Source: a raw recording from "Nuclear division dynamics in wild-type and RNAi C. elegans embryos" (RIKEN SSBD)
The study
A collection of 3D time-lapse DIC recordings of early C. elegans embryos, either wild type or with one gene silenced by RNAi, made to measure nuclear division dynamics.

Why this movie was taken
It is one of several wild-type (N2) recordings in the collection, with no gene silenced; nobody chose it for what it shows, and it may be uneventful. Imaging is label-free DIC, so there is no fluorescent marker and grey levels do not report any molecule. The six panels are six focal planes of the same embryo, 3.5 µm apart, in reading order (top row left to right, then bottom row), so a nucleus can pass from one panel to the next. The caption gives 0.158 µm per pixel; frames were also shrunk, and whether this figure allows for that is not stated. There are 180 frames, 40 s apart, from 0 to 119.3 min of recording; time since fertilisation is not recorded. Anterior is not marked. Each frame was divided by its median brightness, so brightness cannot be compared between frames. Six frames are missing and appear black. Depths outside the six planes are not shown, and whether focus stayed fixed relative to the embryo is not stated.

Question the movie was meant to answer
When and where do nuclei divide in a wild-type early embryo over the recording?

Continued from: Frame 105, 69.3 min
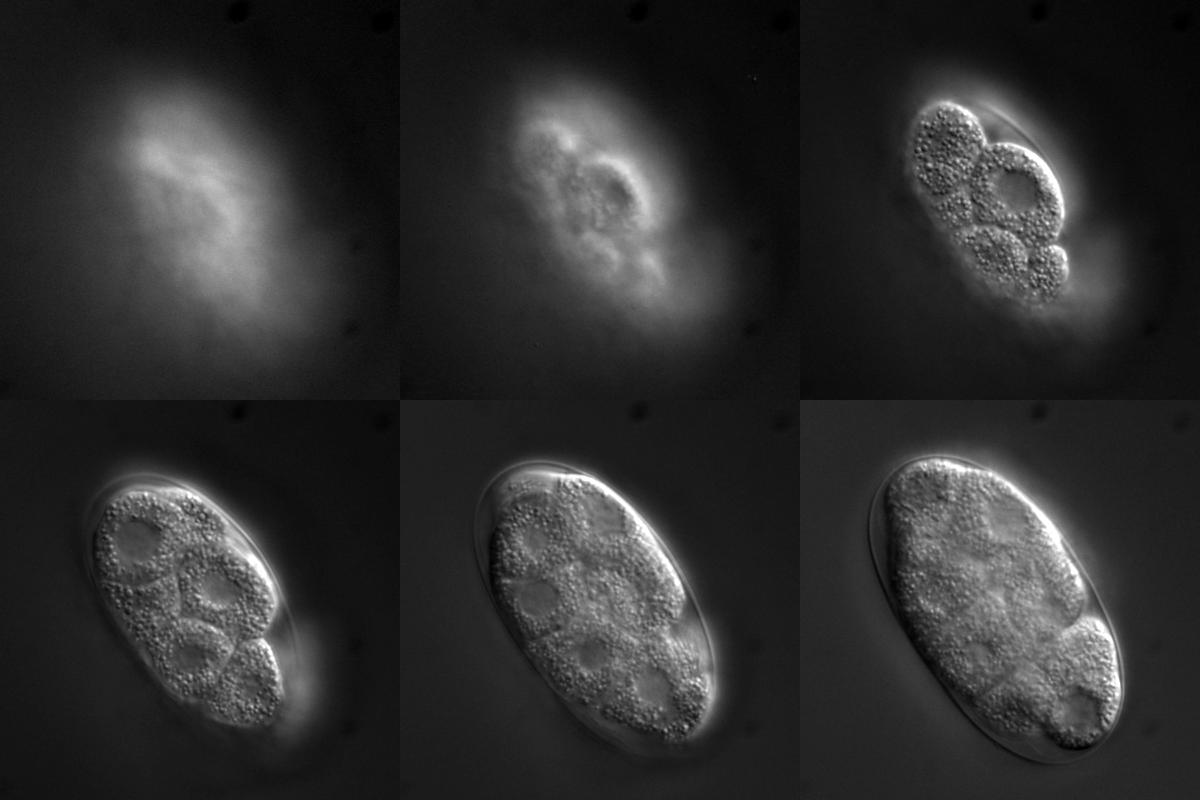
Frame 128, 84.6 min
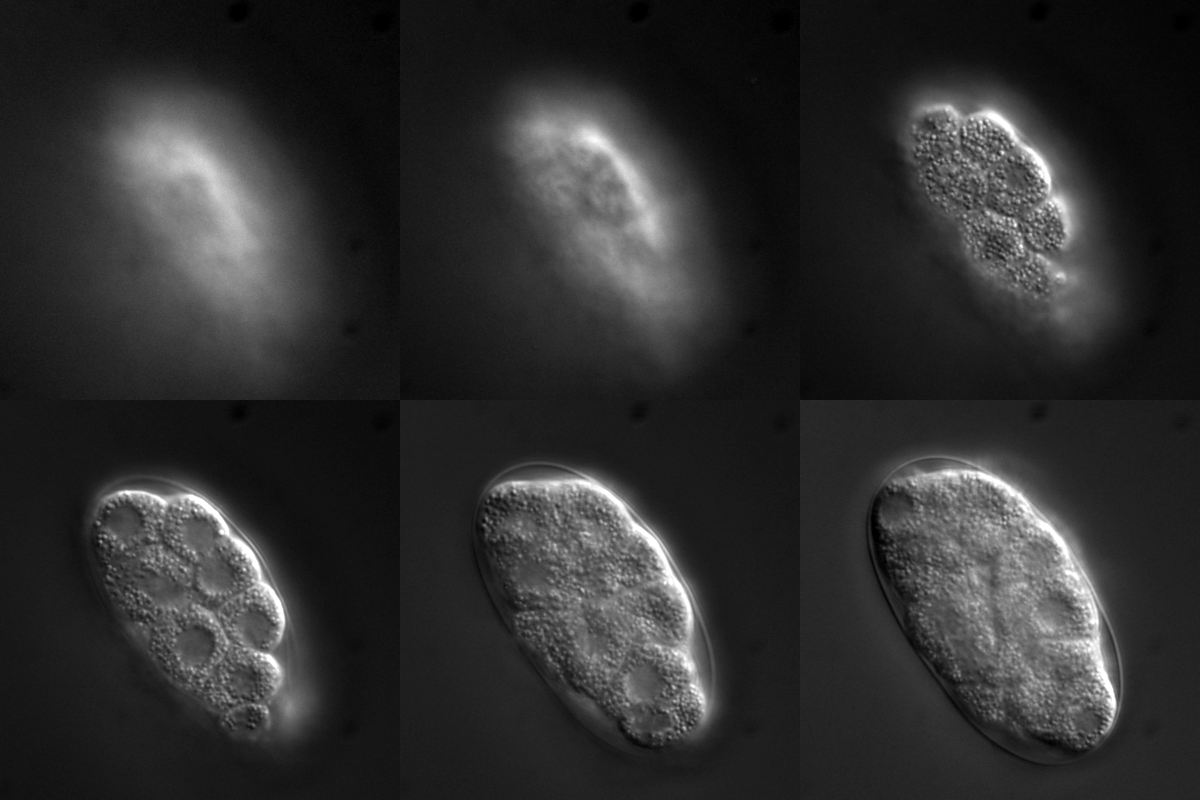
The AB descendants have completed another nearly synchronous round, while the presumptive E daughters remain in interphase. Large AB nuclei persisted at 72.0 min, lost clear edges between 73.3 and 74.6 min, and were replaced by smaller nuclei in newly cleft cells by 77.3 min. That is about 18 min after the preceding round, so the AB cycle is lengthening slightly. The daughters' nuclei have enlarged again, most clearly in the fourth plane, and the anterior and dorsal clefts have partly flattened.

The anterior E-daughter candidate keeps its disc in the fourth plane throughout, and its posterior sister keeps one across the fourth and fifth. In other work, Ea and Ep are the first cells to gain a G2 phase (PMC4309120), lengthened by zygotic, P2-induced WEE-1.1 (PMC4152275), and they ingress at gastrulation; no ingression is resolved here. A ventral nucleus in the deepest plane, possibly an MS daughter, stayed distinct through 82.0 min and has now faded, perhaps entering mitosis.

More small cells crowd the posterior, including one nucleated at the tip since about 74.6 min. C has probably divided, since a cleft cut in beside P3 around 70–71 min where C had rounded up, but whether P3 has produced D and P4 remains uncertain.

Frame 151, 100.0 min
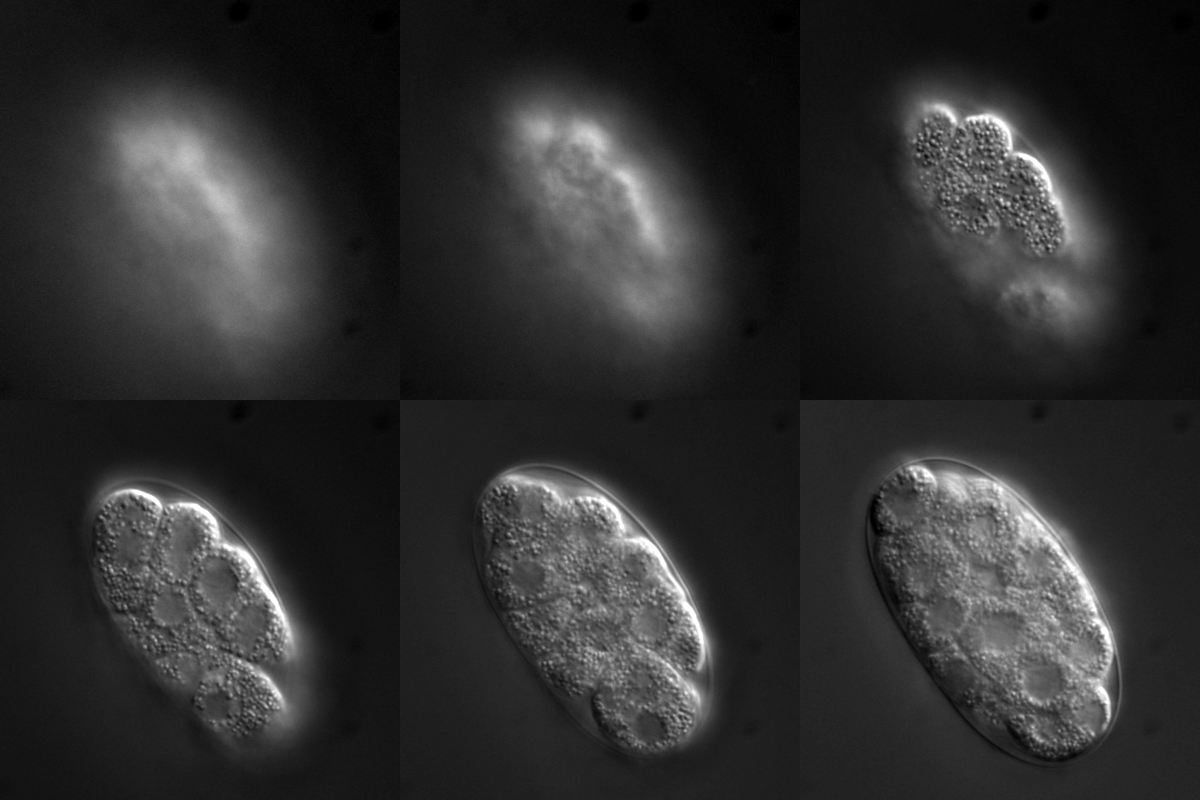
The embryo has probably begun gastrulation, with the two presumptive E daughters sinking inward. The anterior one kept its nucleus but passed from the fourth plane to the fifth by 90.0 min and the sixth by 97.3 min, a descent of about 7 µm. Its posterior sister, with a large nucleus beside it, reached the sixth plane as well. Meanwhile the anterior cells stayed in the third plane as posterior cells left it, and the embryo's sharp cross-section in the fourth to sixth planes changed by only about 2%, which argues against simple focus drift, though a partial roll remains possible. In other work, myosin constricts the exposed surfaces of Ea and Ep, and neighbours close over them (PMC3583717). Small nucleated cells now lie above these nuclei, but closure is not resolved.

The AB descendants stayed in interphase through most of this interval. By 100.0 min their clefts had deepened and several nuclei had lost sharp edges, probably starting mitosis about 26 min after the last round began, so their cycle is lengthening further.

Small ventral nuclei appearing around 90.0 min fit the suspected MS-daughter division. A rounded posterior cell, lineage uncertain, now bulges upward with a distinct nucleus.

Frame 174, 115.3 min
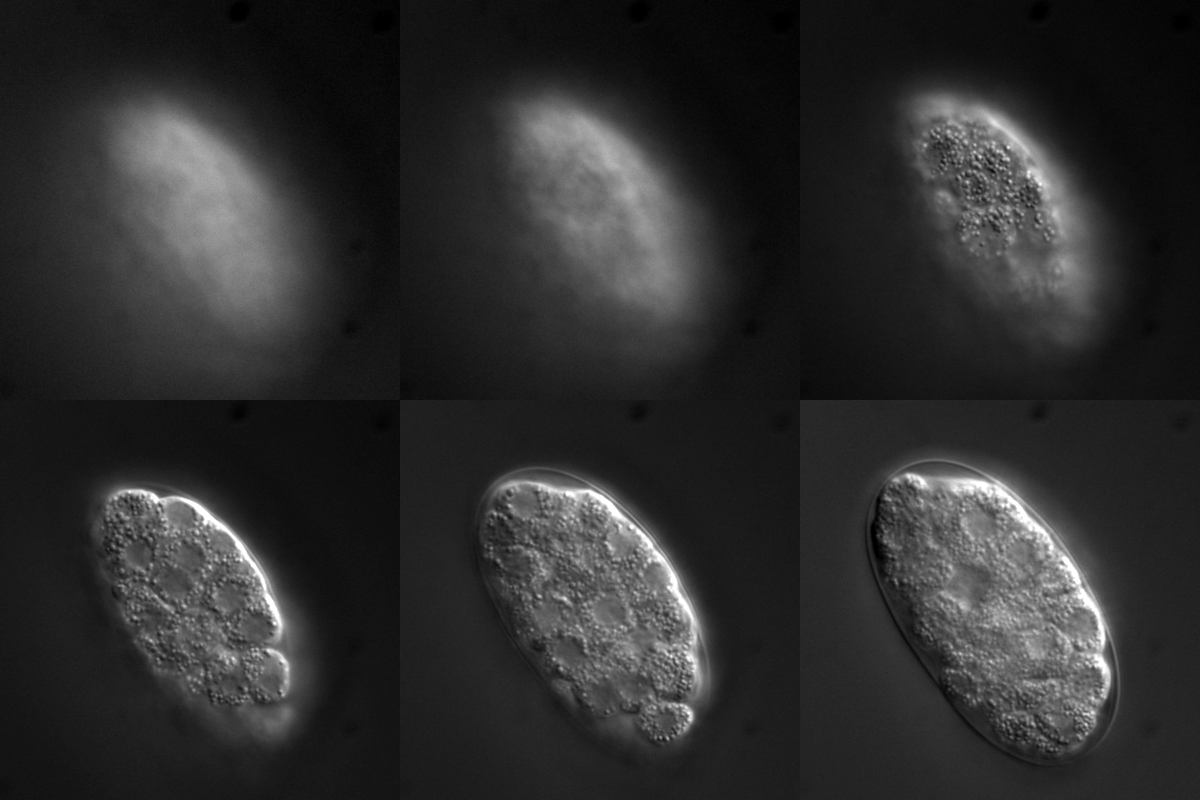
The AB descendants have completed the mitosis starting at 100.0 min, less synchronously than before. Sharp-edged nuclei dwindled by 102.6 min, and smaller ones appeared in neighbouring cells between about 103 and 110 min, the first of them some 27 min after the last set formed. By 115.3 min many have enlarged, and the dorsal clefts have flattened, as expected when mitotic rounding relaxes and cells re-adhere. Individual sisters can no longer be paired.

The presumptive E daughters have probably entered mitosis inside the embryo. The anterior nucleus lost its edge by 104.7 min while its sister stayed sharp beside it in the same deepest plane; the sister then stretched and blurred between 106.0 and 107.3 min. That is about 40 min after their birth at 65.3 min, matching the 40–42 min cycle of Ea and Ep in other work (PMC4152275). Sinking below the stack is less likely, since neither nucleus shifted plane first, but no daughter nuclei are resolved, and gastrulation remains probable rather than shown.

The rounded posterior bulge held two nucleated cells by about 102 min. The nucleus nearer the tip stayed a clear disc to about 112 min and elongated at 113.3 min; by 115.3 min two smaller, nucleated cells occupy that cell's place, so it probably divided.

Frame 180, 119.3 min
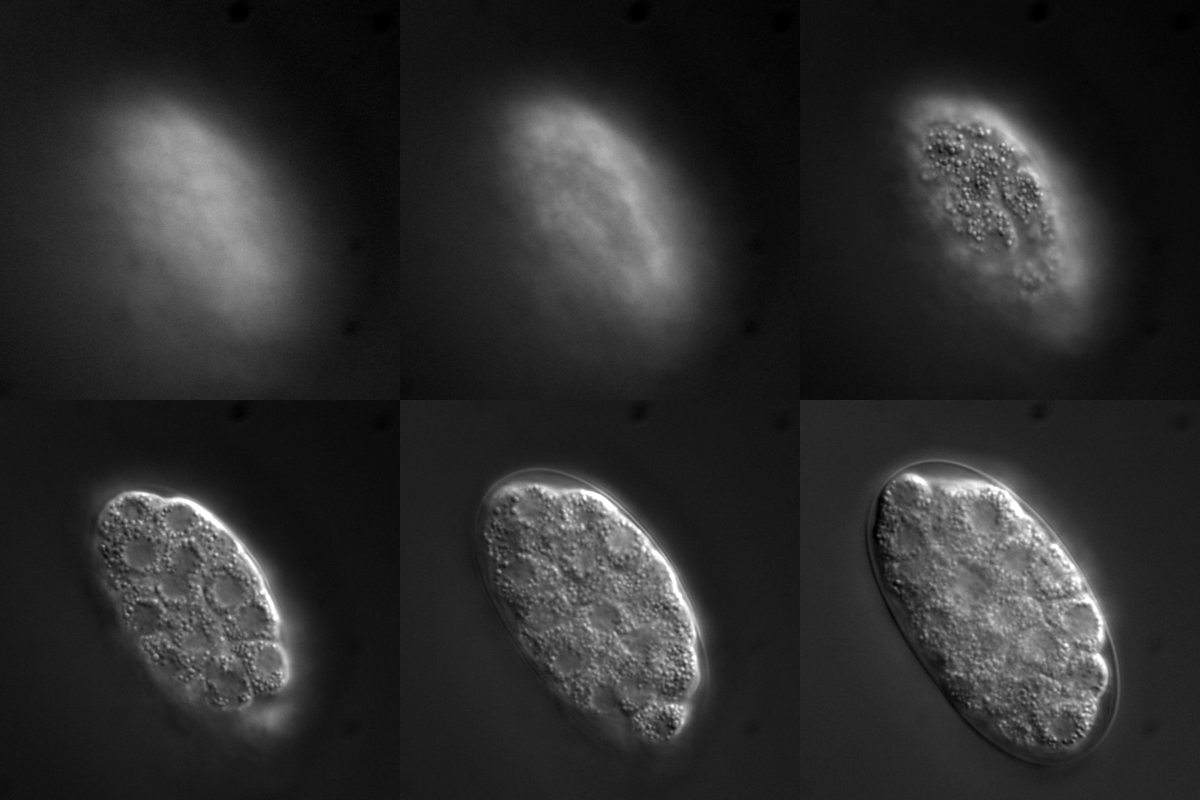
The embryo ends the recording mostly in interphase, with no new round of AB division under way. Many AB-descendant nuclei stay as broad, sharp-edged discs in the fourth plane, and the cleft between the anterior cells there has grown shallower, fitting continued relaxation and re-adhesion after mitosis.

Cells are still rearranging at the posterior. The small rounded cell near the tip, clearly nucleated at 115.3 min in the fifth plane, has flattened against its neighbours and its disc is indistinct there, but a sharp disc has stood directly beneath it in the sixth plane since 118.0 min. Its nucleus has therefore probably tilted deeper rather than broken down, unless the disc belongs to an underlying cell. In the fourth plane, the neighbouring rounded cells both show nuclei, so they too are in interphase. E-cell internalisation remains unresolved.

Across the recording, AB-lineage mitoses began near 24, 40, 56, 74 and 100 min. This gradual slowing is typical of wild type; in other work the lengthening lies between mitoses rather than within them and scales with falling cell volume, possibly through the ratio of nuclear to cell volume (PMC4309120).

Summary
This wild-type embryo partitions one large cell through polarised, lineage-timed divisions, with little growth. At 0.0 min the zygote was at pseudocleavage. Its furrow mostly relaxed by 3.3 min as the pronuclei met, and their envelopes broke down by 8 min. The first cleavage (about 10.7–13.3 min) made a larger AB and smaller P1. AB entered mitosis near 24 min, and its skewed division placed ABa and ABp. P1 divided by 28.7 min into EMS and P2, completing the diamond-shaped four-cell embryo. AB descendants then entered further mitoses near 40, 56, 74 and 100 min, while posterior lineages lagged. Presumptive E daughters, born at about 65 min, kept interphase nuclei for about 40 min and sank through the planes at about 90–97 min, so gastrulation probably began. Most visible cells ended in interphase. In other work, PAR polarity, cell contacts and inherited or zygotic cell-cycle regulators produce this order. None of these molecules was visible here.

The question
Partly answered. Timing and position are clear for the zygote (8–13 min), AB (24–27 min) and P1 (about 25–28.7 min), shown by frames at 9.3, 18.0, 25.3, 26.0 and 32.7 min. The next round is fairly clear: ABa and ABp from 39–41 min, EMS by 45.3 min and P2 by 48.7 min. Later AB rounds are timed as populations (56–59, 73–77 and 100–110 min), without resolved sister pairs. Presumptive E divided at 64–65.3 min and MS probably about a minute earlier. C probably divided around 70 min, and the E daughters probably entered mitosis at 105–107 min. P3 and MS-daughter divisions remain uncertain. Chromosomes are not resolved, so mitosis is inferred from nuclear loss and reappearance. The embryo also left the upper planes, and some nuclei lay below the stack.

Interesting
1. AB cycles lengthened from about 16–18 min to about 26 min at the last interval. This could reflect slower S phase as nuclei occupy more of each cell; in other work the lengthening is intermitotic and follows cell volume (PMC4309120). I am confident of the slowing, less of its cause. Histone and PCNA reporters could separate the phases, and altering ploidy or cell volume would test the ratio.

2. Presumptive E-daughter nuclei persisted from their formation after the 65 min division to about 105 min while deepening, matching the known 40–42 min cycle. A G2 delay might give endoderm time to ingress, but in other work *wee-1.1* loss shortens this cycle and gastrulation still succeeds (PMC4152275), so the full delay is not essential. Their identity is probable, but internalisation is unproven. An *end-1/3* reporter with membrane and myosin markers in deeper stacks could test it; comparing *wee-1.1* with *end-1/3* loss would separate cycle length from endoderm fate as the cause of ingression.

3. Clefts deepened around mitosis and flattened in interphase (40.7, 100–115 min). Cortical tension and adhesion may alternate with the cycle. The association is fairly clear, the mechanism a guess. Imaging NMY-2 and HMR-1, with micropipette tension measurements, could test it; acute NMY-2 inactivation should reduce the deepening.

